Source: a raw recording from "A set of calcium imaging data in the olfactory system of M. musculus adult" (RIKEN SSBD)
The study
The authors use in vivo two-photon calcium imaging at several stages of the adult mouse olfactory system, and compare activity during nasal airflow with activity during odors at several dilutions.

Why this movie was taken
It is one trial of a concentration series (valeraldehyde from 1:100 to 1:8100, plus a no-odor blank). This trial is valeraldehyde 1:2700, read from the file label. The mouse is tracheotomized, with artificial sniffing at one cycle per 0.6 s (inferred). GCaMP3 (brighter when calcium rises) is in mitral/tufted cells; that these are dendrites in glomeruli is inferred. Both panels show the same 509 x 24 µm strip, 0.66 µm per pixel. Top: fluorescence in gray, lightly smoothed. Bottom: dF/F against the mean of 48-53 s, blurred by 4 µm: black no change, red +30%, yellow +80%, white +150% or more, blue -25%, cyan -50%. Frames are 0.106 s apart, each the mean of 3 scans, from 48.0 to 69.8 s of a 73 s recording. Stimulus times were not recorded; odor onset at about 55 s is an estimate, and its end is unknown. There is no motion or bleaching correction, and detector offset is not subtracted. The trial was not chosen for what it shows and may be uneventful.

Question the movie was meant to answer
Does mitral/tufted cell calcium change around the estimated odor time at this dilution, where along the strip and in which direction, and does it follow the sniff cycle?

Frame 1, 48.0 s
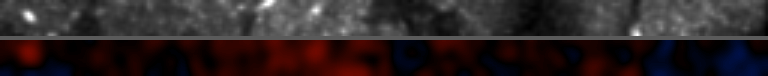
Mitral and tufted cells, the output neurons of the olfactory bulb, are being filmed where their apical dendrites probably branch inside glomeruli. In the mouse, sensory neurons sharing one odorant receptor converge on a glomerulus and excite these dendrites with glutamate, while periglomerular and other local interneurons restrain them. Depolarization lets calcium in, and GCaMP3 reports it with a lag of tenths of a second. Airflow alone can drive the sensory neurons, which are also mechanosensitive, so artificial sniffing may impose a rhythm before any odor comes. The test is whether dilute valeraldehyde adds to, suppresses or retimes that activity, and in which glomeruli.

The dendrites are now in a pre-odor state with low, uneven calcium. Fine-grained GCaMP3 neuropil forms patches roughly 50–100 µm wide, as expected for glomeruli, and the dark gaps between them are probably interneuron-rich borders or blood vessels. A few compact bright spots may be thick dendrites or small tufted cell bodies. GCaMP3 is modestly above its own baseline mean across the patches in the mid-left stretch and at one bright spot near the left end, and slightly below it at the far right. This could be ongoing or sniff-related activity, but one frame cannot separate that from noise, slight motion or bleaching.

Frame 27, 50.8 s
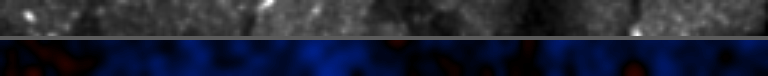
The mitral and tufted dendrites in the mid-left patches are rising and falling with a regular 0.6 s beat before any expected odor. GCaMP3 in the patch nearer the middle peaks at 48.7, 49.3, 49.9 and 50.4 s and is low at 48.4, 49.0, 49.6, 50.2 and 50.8 s, moving about 10% either side of its mean. Swings that reverse every cycle across the whole patch rule out bleaching or pixel noise as the source of the opening elevation.

The spacing matches the inferred sniff cycle. In mice, airflow alone reaches sensory axons in about half of glomeruli and mitral dendrites in about 80% (PMC13116878), so each inhalation probably drives receptor input that then decays or is cut by local inhibition. Weaker swings of about 4–6% share the beat in the left neighbour and in the patch on the inner side of the far-right dark border. The far-right patch does not: it rises once by about 14% near 48.6–48.9 s and is slightly low at 49.6–50.0 s. Its slower changes probably reflect other input or spontaneous activity, though small depth shifts could add to them.

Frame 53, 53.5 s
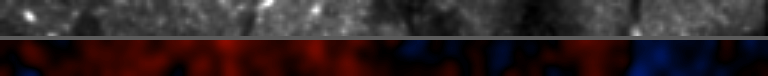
The mitral and tufted dendrites are still in their pre-odor rhythm. The two neighbouring mid-left patches peak together near 51.1, 51.7, 52.2–52.3, 52.9 and 53.5 s, with lows near 51.4, 51.9–52.0, 52.5 and 53.2 s. The patch nearer the middle swings by about 10% either way and its left neighbour by about 6%. Ten or so successive cycles at 0.6 s now support airflow-driven receptor input on each sniff and leave no need for a slower rhythm.

The far-right patch behaves differently. It is slightly low at 51.2 s, about +10% at 51.7 s, about −10% at 52.5 s and near baseline again by 53.0 s, so its changes are slower and not locked to the sniff. At 51.2 and 53.5 s the difference changes sharply at the dark border beside it, as expected if separate glomeruli receive different input. A uniform focus shift would not readily do this, though local tissue movement might. Nothing sustained has begun.

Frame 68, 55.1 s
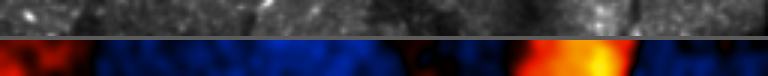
The mitral and tufted dendrites of one glomerulus have just responded strongly, probably to the first odor-laden sniff. The roughly 75 µm patch on the inner side of the far-right dark border sits near baseline at 54.8 s, starts up at 55.0 s and reaches about +40–80% by 55.1 s, several times its earlier sniff-paced swings of about 5%. The rise stops sharply at that border, and neighbouring structures stay in place, which argues against a focus shift. The timing fits the estimated onset. Valeraldehyde-sensitive receptor neurons probably release glutamate here, with external tufted cells perhaps amplifying it. The left-end patch also begins to rise, by about 10–20%, perhaps through a less sensitive receptor.

The mid-left dendrites fall to about −7 to −12% at 55.1 s, but they dipped similarly at 53.7 and 54.3 s, with a high between. This is the expected sniff trough, so lateral inhibition is not yet shown.

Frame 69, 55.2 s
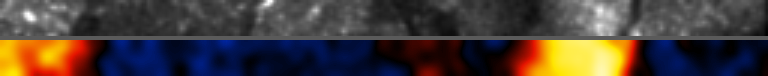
The mitral and tufted dendrites of a second glomerulus are now strongly recruited, so valeraldehyde probably drives at least two receptor channels here. In the left-end patch calcium climbs from about +10–20% to +30–70% within 0.1 s, ending at the dark gap beside it, while the first responder reaches about +70–120%. The left-end dendrites trail by roughly one frame. Their receptor neurons may bind the odor less tightly or meet it later in the nasal airflow, though a smaller response crossing the noise later could look similar at this instant. The left-end rise is uneven, with a weaker core, perhaps because different cells' tufts mix there.

The mid-left dendrites should now be climbing out of their sniff trough. The patch nearer the middle does so, from about −12 to −5%, but its left neighbour stays at about −8%, although it was slightly above baseline at the same phase one sniff earlier. Inhibition recruited by the active glomeruli is an early possibility, but one missed upswing cannot prove it. The dim neuropil nearer the middle rises only about 10% in one small spot, too little to call a response.

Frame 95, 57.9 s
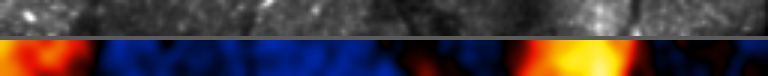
The mitral and tufted dendrites of both responding glomeruli ride high on the odor and pulse with each sniff. The first responder averages about +120% at 55.6–55.7 s and 56.4 s (parts above +150%), falls to +65–85% in troughs at 56.0, 56.7 and 57.2 s, and still peaks at +105% by 57.5 s. The left-end tufts pulse too, but their peaks shrink from about +110% at 56.4 s to +75% at 57.5 s, and they are at only +40% at 57.9 s, just past a trough. Receptor adaptation or growing local inhibition probably weakens them faster, as a less sensitive input might.

The mid-left left neighbour stays below baseline through every cycle, averaging about −9% until 56.5 s and peaking no higher than baseline afterwards. The patch nearer the middle keeps near-normal peaks of +8–10% at 55.8 and 56.5 s, then only about +2%. In the no-odor blank the left neighbour rises by 5–10% over the same seconds, so odor-evoked inhibition is likely here. The far-right dendrites gain about 10% at 56.0 and 56.7 s, no more than their pre-odor swings. One spot in the dim neuropil reaches about +25% and fades toward +10–15%; it does almost the same in the blank, so delivered airflow may drive it.

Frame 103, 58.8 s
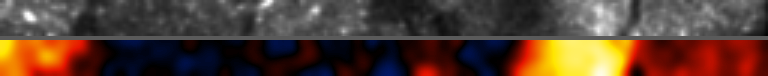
The mitral and tufted dendrites of both responding glomeruli are still being driven, with calcium riding up and down on each sniff. The first responder peaks near 58.1–58.2 s at about +100%, falls to about +65% at 58.5 s and is back at +100% by 58.7 s, and the left-end tufts rise and fall with it on a sinking plateau. Each inhalation probably renews receptor input before calcium and GCaMP3 have fully decayed, leaving a pulsed plateau.

The mid-left dendrites reach baseline at 58.3 and 58.8–58.9 s, some 0.1–0.2 s after the responders peak. Before odor the first responder led them by only about 0.05 s, so odor has probably advanced its phase within the sniff, as stronger receptor input reaching threshold earlier would do.

The far-right dendrites step up about 10–17% at 58.3 s and stay up through the 58.5 s trough. This outlasts their earlier brief swings, so weak, late recruitment is possible, though a local focus change is not excluded. The spot in the dim neuropil persists at about +10–20%, dipping at 58.5 s, so it too follows the sniff.

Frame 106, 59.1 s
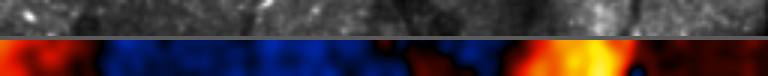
The mitral and tufted dendrites are sliding into the next sniff trough while odor drive probably continues. The first responder falls from about +100% at 58.8 s to about +60–65% at 59.0–59.1 s, and the left-end tufts drop from about +45–50% to +23%. Losing a third to a half of the signal in 0.3 s fits calcium clearance and GCaMP3 decay during a pause in receptor input. The trough comes 0.6 s after the one at 58.5 s and is hardly deeper in the first responder, so adaptation is not evident there over this single cycle.

The mid-left dendrites hold near baseline through 58.9 s, while the responders already decline, then fall together to about −10% by 59.1 s. This again shows their lag. Their troughs are little deeper than before odor, but their peaks again stop near baseline, where pre-odor peaks reached +5–10%. Odor-evoked inhibition therefore seems to act mainly by shaving the airflow peaks.

The far-right dendrites sink from about +17% to about +6%, weakening my suggestion of sustained late recruitment. The spot in the dim neuropil also fades to about +8%, in step with the sniff.

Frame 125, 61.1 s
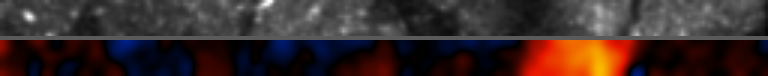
The mitral and tufted dendrites of both responding glomeruli appear to be losing their odor drive. Calcium still rebounds at 59.3, 60.0 and 60.5 s, with the first responder at about +90–97% and the left-end tufts at about +40–46%. Then the left-end tufts fail to rebound at all and are near baseline by 61.1 s, while the first responder gives one reduced pulse, from +50% to +63% at 61.0 s, before dropping to about +47%.

This is not just a sniff trough: 61.1 s shares the sniff phase of 60.5 s, when both were strong. The mid-left dendrites continue their airflow rhythm, low at 60.9–61.0 s and at baseline by 61.1 s, so sniffing has probably not stopped. Odor leaving the nose fits best, since adaptation had been shrinking successive peaks gradually, not in one step. More sniffs are needed to confirm it.

The left-end tufts lose nearly all their response while the first responder keeps about half. A more sensitive receptor still detecting residual valeraldehyde could explain this, and in the 1:900 trial the first responder alone keeps pulsing for seconds after the left-end tufts stop. Slower calcium clearance remains possible.

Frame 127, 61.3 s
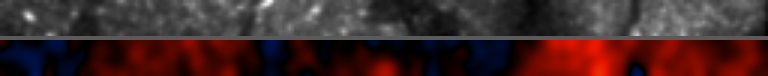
The mitral and tufted dendrites of the first responder are losing calcium without renewed odor drive, while airflow probably still paces their neighbours. The first responder falls steadily from about +47% to +23% in 0.2 s, and the left-end tufts slip to or slightly below baseline. At the same sniff phase around 58.8 s the first responder was near +100%, so this sniff has largely failed to renew the response. Odor leaving the nose therefore gains support. The steady fall now resembles calcium clearance plus GCaMP3 decay.

The left neighbour of the mid-left pair rises meanwhile from baseline to about +10% at 61.2–61.3 s, its first high above baseline by more than about 2% since odor onset. The patch nearer the middle reaches only about +2–4%, no more than during the odor. Airflow still paces both, so release from inhibition is plausible for the left neighbour, which had been held down most, although one sniff cannot prove it. The far-right dendrites climb to about +13%, still within their earlier swings.

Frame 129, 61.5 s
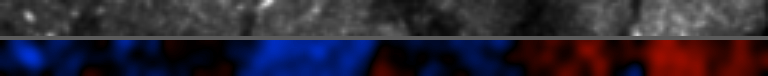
The mitral and tufted dendrites of the first responder have now lost almost all their odor-evoked calcium, and no sniff has renewed it. GCaMP3 there falls from about +23% to +8% in 0.2 s, whereas at the same sniff phase, at 59.1 s, it still held about +65%. Odor having left the nose remains the best explanation, and residual valeraldehyde driving this glomerulus becomes unlikely. The left-end tufts go slightly below baseline, most clearly at the compact bright spot (about −18%), which could be after-inhibition, bleaching or slight movement.

The mid-left dendrites enter their trough at the expected phase, so airflow probably still paces them. The patch nearer the middle falls further, to about −13%, while its left neighbour slips only from about +10% to around baseline. The left neighbour's whole cycle has therefore moved upward, while the nearer patch keeps its odor-time level, so any release from inhibition is not yet general. The far-right dendrites hold near +12% through this trough, consistent with separate input.

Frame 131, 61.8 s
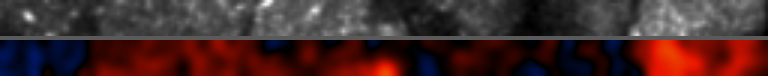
The mitral and tufted dendrites are back to airflow-paced activity, without the strong odor response. The first responder has settled around baseline, though 61.7 s shares the sniff phase of 60.5 s, when it reached about +92%. The left-end tufts stay slightly below baseline. A second missed renewal strengthens the case that odor has left the nose.

The mid-left dendrites recover on schedule: the left neighbour climbs to about +12% while the patch nearer the middle goes from about −13% to +8%. Rapid recovery fits a sniff trough better than lasting inhibition.

The far-right dendrites climb from about +12% to +24%, and to +35–40% in a streak beside the dark border, beyond their earlier swings and stopping sharply at that border. Post-odor release from inhibition or a late odor-off response is plausible, but local tissue movement could contribute. A small spot at the near edge of the dim neuropil, separate from the one that brightened during odor, also jumps to about +30%. It sat about 5–10% below baseline during the odor, so it may be rebounding or rejoining its mid-left neighbours.

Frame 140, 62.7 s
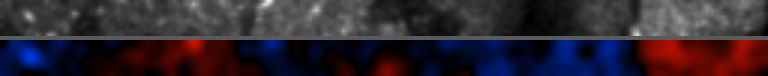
The mitral and tufted dendrites of both responding glomeruli have not only lost the odor response but dipped below baseline. The first responder slips to about −8%, and the left-end tufts fall to a similar level, reaching about −18% at the compact bright spot. The mid-left dendrites rise above baseline meanwhile, so uniform bleaching is a poor explanation; lingering inhibition or an after-hyperpolarization is plausible, though slight movement could dim that compact spot. The first responder shows no such dip in the no-odor blank.

Airflow still paces the mid-left dendrites: both patches are high at 61.8–62.0 s, low at 62.1–62.2 s, high again at 62.4–62.5 s (about +18%) and fading by 62.7 s. The patch nearer the middle now peaks above its pre-odor highs, which release from weak odor-time inhibition could explain. The spot at the edge of the dim neuropil follows the same phase, suggesting airflow drives it too.

The far-right dendrites pulse as well, near +29% at 61.9–62.0 s, +18% at 62.2 s and +30% at 62.5 s, then ease to about +14%. Raised activity lasting several sniffs makes a post-odor rebound plausible, with airflow riding on it, but local movement remains possible.

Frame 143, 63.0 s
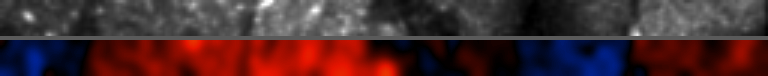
The mitral and tufted dendrites of the mid-left glomeruli are answering another sniff, more strongly in one of them and with no return of the odor pattern. From 62.8 s both climb; the patch nearer the middle goes from about baseline to +24% by 63.0 s, above its +18% on the previous sniff, while its left neighbour reaches about +16%, no more than before. This comes 0.6 s after the last peak, with structures in place, so renewed receptor input on the sniff is the likeliest driver. The nearer patch reaches peaks just as large at this time in the no-odor blank, so release from valeraldehyde-evoked inhibition is not needed; the end of stimulus airflow or a more excitable circuit could enlarge them.

Both odor responders stay about 5–10% below baseline and do not join this sniff, although the first responder followed airflow weakly before odor. Lingering inhibition or after-hyperpolarization of the responders remains plausible. The far-right dendrites ease to about +10% while their mid-left neighbours rise, as a fading rebound would, although slow tissue drift is not excluded.

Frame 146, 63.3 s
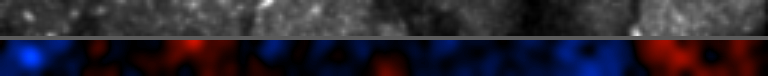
The mitral and tufted dendrites of the mid-left glomeruli are finishing the airflow-paced response and entering the next trough, on schedule 0.6 s after the low at 62.7 s. The patch nearer the middle drops from about +24% to baseline or slightly below by 63.3 s. Its left neighbour holds its level at 63.1 s, then falls less completely, to about +4%. Receptor input probably pauses between inhalations while calcium is cleared, perhaps helped by local inhibition. No plateau builds up, unlike during odor.

The first responder stays about 8% below baseline. The left-end compact spot dips again to about −20%, as at 62.7 s, so a weak sniff rhythm may ride on its lingering depression, though slight movement could also dim it.

The far-right dendrites stop fading: they rise slightly to about +13% at 63.1–63.2 s, about 0.1 s after the mid-left peak, and ease again to about +10% by 63.3 s. This weakens my simple fading-rebound reading and fits a sniff-paced input with its own later timing, though local movement remains possible.

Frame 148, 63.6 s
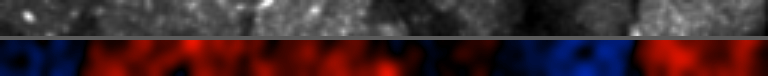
The mitral and tufted dendrites of the mid-left glomeruli are answering another sniff, again without the odor pattern. At 63.4–63.5 s the left neighbour is slightly above baseline and the patch nearer the middle slightly below; within one frame both reach about +12%, 0.6 s after the previous rise. Their different trough levels make the left neighbour look earlier, and neither can be seen to start first in this cycle. The patch nearer the middle is lower than at 63.0 s, so its enlarged response may not be lasting, unless it is still climbing.

The left-end compact spot recovers from about −20% to near −5% without shifting sideways. Dips at 62.7 and 63.3 s with recoveries between strengthen the case for weak sniff-paced input there, though small focus changes remain possible. The first responder stays a little under 10% below baseline and does not join.

The far-right dendrites rise too, from about +9% to +16%, beginning while the mid-left patches are still in their trough. At the same phase 0.6 s earlier they were fading, so a simple sniff rhythm does not fully explain them.

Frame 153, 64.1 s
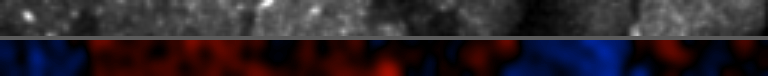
The mitral and tufted dendrites in the far-right patch finish a burst of calcium. They climb to about +25% at 63.7–63.8 s (+30–45% in one streak beside the dark border), then fall to around baseline by 64.1 s. The internal texture stays in place, and the 0.3 s fall is faster than the first responder's loss after odor. It follows pulses near 61.9, 62.5 and 63.2 s, each just behind a mid-left peak, so this looks like the last of several sniff-paced pulses on a raised level. An input that stops, followed by clearance and GCaMP3 decay, therefore fits better than slow tissue drift, and my slow-rebound idea weakens. Quick focus changes remain possible.

The mid-left dendrites complete another airflow cycle. The patch nearer the middle was still climbing at 63.6 s: it reaches about +17% at 63.7 s, less than at 63.0 s but above its pre-odor peaks. It dips to about −4% by 64.0 s while its left neighbour stays slightly above baseline, then recovers.

The first responder stays about 10% below baseline, suggesting lasting depression or bleaching. The left-end spot recovers to near baseline at 63.7 s, then dips again to about −10%.

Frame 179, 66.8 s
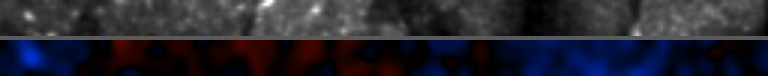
The mid-left mitral and tufted dendrites keep answering airflow long after the odor drive has gone. Both patches peak near 64.2, 64.8–64.9, 65.5, 66.0–66.1 and 66.6–66.7 s, at about +10–17%, with troughs between them near 64.5, 65.1, 65.7–65.8 and 66.3 s; by 66.8 s they are falling again. In the troughs the patch nearer the middle goes about 5–10% below baseline while its left neighbour stays near baseline. These peaks slightly exceed the pre-odor highs, several seconds after odor drive faded, so simple release from odor-time inhibition explains them less well than raised local excitability or varying airflow. The spot at the edge of the dim neuropil joins each peak, and a wider patch within the dim neuropil now pulses too, to about +14% at 65.4 s and +8–10% later, supporting airflow drive there.

The first responder stays about 5–10% below baseline. The left-end compact spot dips to about −15% at 64.5, 65.8, 66.3 and 66.8 s, on its previous trough phase, keeping a weak sniff rhythm plausible. The far-right dendrites stay near or just below baseline, with no second burst.

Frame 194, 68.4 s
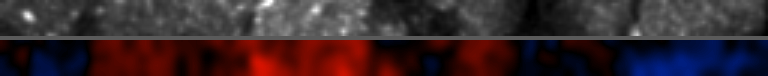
The mitral and tufted dendrites are still being paced by airflow, and part of the dim neuropil pulses more strongly with it as a coherent patch about 45 µm wide. Its calcium reaches about +14% at 67.3 s and +22% (parts near +30%) at 67.8 s, falls to about +4% at 68.1 s and recovers to +12% at 68.3 s. Both mid-left patches peak at 67.3, 67.8–67.9 and 68.3–68.4 s, with troughs at 67.6 and 68.1–68.2 s, as expected for a 0.6 s cycle. The dim patch is already up at 67.7 s while they are only leaving their trough, so it is probably a separate, weakly labelled glomerulus that responds slightly earlier in the sniff.

The patch nearer the middle reaches about +16% at 68.4 s, still above its pre-odor peaks long after odor. Fluctuating excitability or airflow therefore fits better than release from odor-time inhibition.

A brief sideways tissue movement of about 1.4 µm near the left end at 67.4 s creates paired gains and losses around bright spots. It lasts about one frame, so it does not account for that spot's earlier repeated dips. The first responder nears baseline by 68.4 s, weakening bleaching as the explanation for its depression, while the far-right dendrites sit about 7% below baseline.

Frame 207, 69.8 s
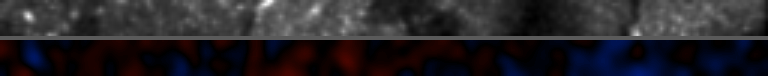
The mitral and tufted dendrites end the movie in airflow-paced activity, with no return of the odor response. The mid-left patch nearer the middle falls from about +16% at 68.4 s to −8% at 68.7 s, rises to +18% at 69.1 s, dips to about −4% at 69.4 s, is up at +15% by 69.6 s and fades by 69.8 s. This is the 0.6 s cycle. Its left neighbour follows the same beat but now swings lower, from about −5 to +7%, and at 69.2 s is already near baseline while the nearer patch is at +12%, so it does not always fall later, as 63.3 s suggested.

The dim patch pulses with them, from about −2% at 68.7 s to +12% at 69.1 s and from +2% at 69.3 s to +11% at 69.5 s, leading slightly, which supports a separate glomerulus with its own timing. The far-right dendrites recover from about −12% at 68.7 s to near baseline by 69.2–69.6 s. At 69.6 s nearly every patch brightens slightly, including the first responder, so a shared sniff or a brief focus change could contribute. The first responder otherwise remains within about 10% of baseline, making permanent depression or strong bleaching unlikely.

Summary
Mitral and tufted dendrites in olfactory glomeruli probably receive glutamate from sensory neurons driven by airflow or odor, while local interneurons limit the response. GCaMP3 reports the resulting calcium. Before 54.8 s, the mid-left dendrites rose and fell by about 6–10% either way every 0.6 s, and the later first responder did so more weakly. Between 55.0 and 55.2 s, two separate patches, probably glomeruli, responded strongly: first the one just inside the far-right dark border, then the left-end one about 0.1 s later. Both averaged above +100% by 55.7 s and pulsed with each sniff, as expected if each inhalation renews input before calcium and GCaMP3 decay. Peaks shrank from about +120 to +90% in the first responder but from about +110 to +40% at the left end. Meanwhile the mid-left left neighbour stayed about 5–10% below baseline, and its neighbour nearer the middle fell less. Drive faded after 60.6 s and was nearly gone by 61.5 s, probably because odor left. Both responders then dipped below baseline; the first largely recovered, arguing against strong bleaching. The mid-left rhythm continued to 69.8 s with peaks larger than before odor. The far-right dendrites gave a late, pulsed rise from 61.6 to 64.1 s.

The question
Yes at this dilution. Calcium rises near the estimated onset in two patches, the left end and the inner side of the far-right border. The blank supports valeraldehyde as the cause: there the first responder gains only about 5% on average. The left-end patch reaches +20–30% in the blank, so delivered airflow or trace odor may add to its rise. Calcium also decreases: every left-neighbour cycle during odor averages lower (−4 to −10%) than any before it (−2 to +1%), the 1:8100 trial repeats this, and the blank shows a rise of 5–12%. Odor-evoked inhibition is the likely cause, though no inhibitory signal is imaged. Activity follows a 0.6 s cycle throughout in the mid-left patches and during odor in both responders, without a sniff trace to confirm it. Odor also retimes it: the first responder leads the mid-left by about 0.05 s before odor and 0.14 s during it, with no change in the blank.

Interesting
1. Glomeruli driven by airflow are suppressed while odor drives others, but this split depends on dilution: the suppressed mid-left patches are strongly excited at 1:900 and 1:100. Other work finds glomeruli that switch from suppression to excitation as concentration rises, explained by inhibitory circuits (PMC11908152). Fairly sure of the pattern, moderate confidence in inhibition. Test by blocking GABA receptors with airflow recorded.

2. The responders' advance within the sniff recurs at 1:8100. Stronger receptor input may bring the cells to threshold earlier, though changed calcium kinetics could also shift the peak. Sure of the shift, moderate to low confidence in the cause. Test with faster indicators or spike recording.

3. The left-end tufts trail at onset even when each rise is scaled to its own peak, weaken faster and stop sooner. Across 1:8100 to 1:900 their onset-phase response grows while the first responder's stays near its maximum, so their receptor is probably less sensitive. Moderate confidence. Image receptor terminals.

4. The far-right late rise (+25–30%) is weaker in the 1:8100 trial and only brief in the blank, so an off-response, release from inhibition or spontaneous bursting all remain possible. Large mid-left peaks after 61 s also occur in the blank, most clearly nearer the middle, so they need not be an odor after-effect. Low confidence. Vary odor and airflow durations separately.

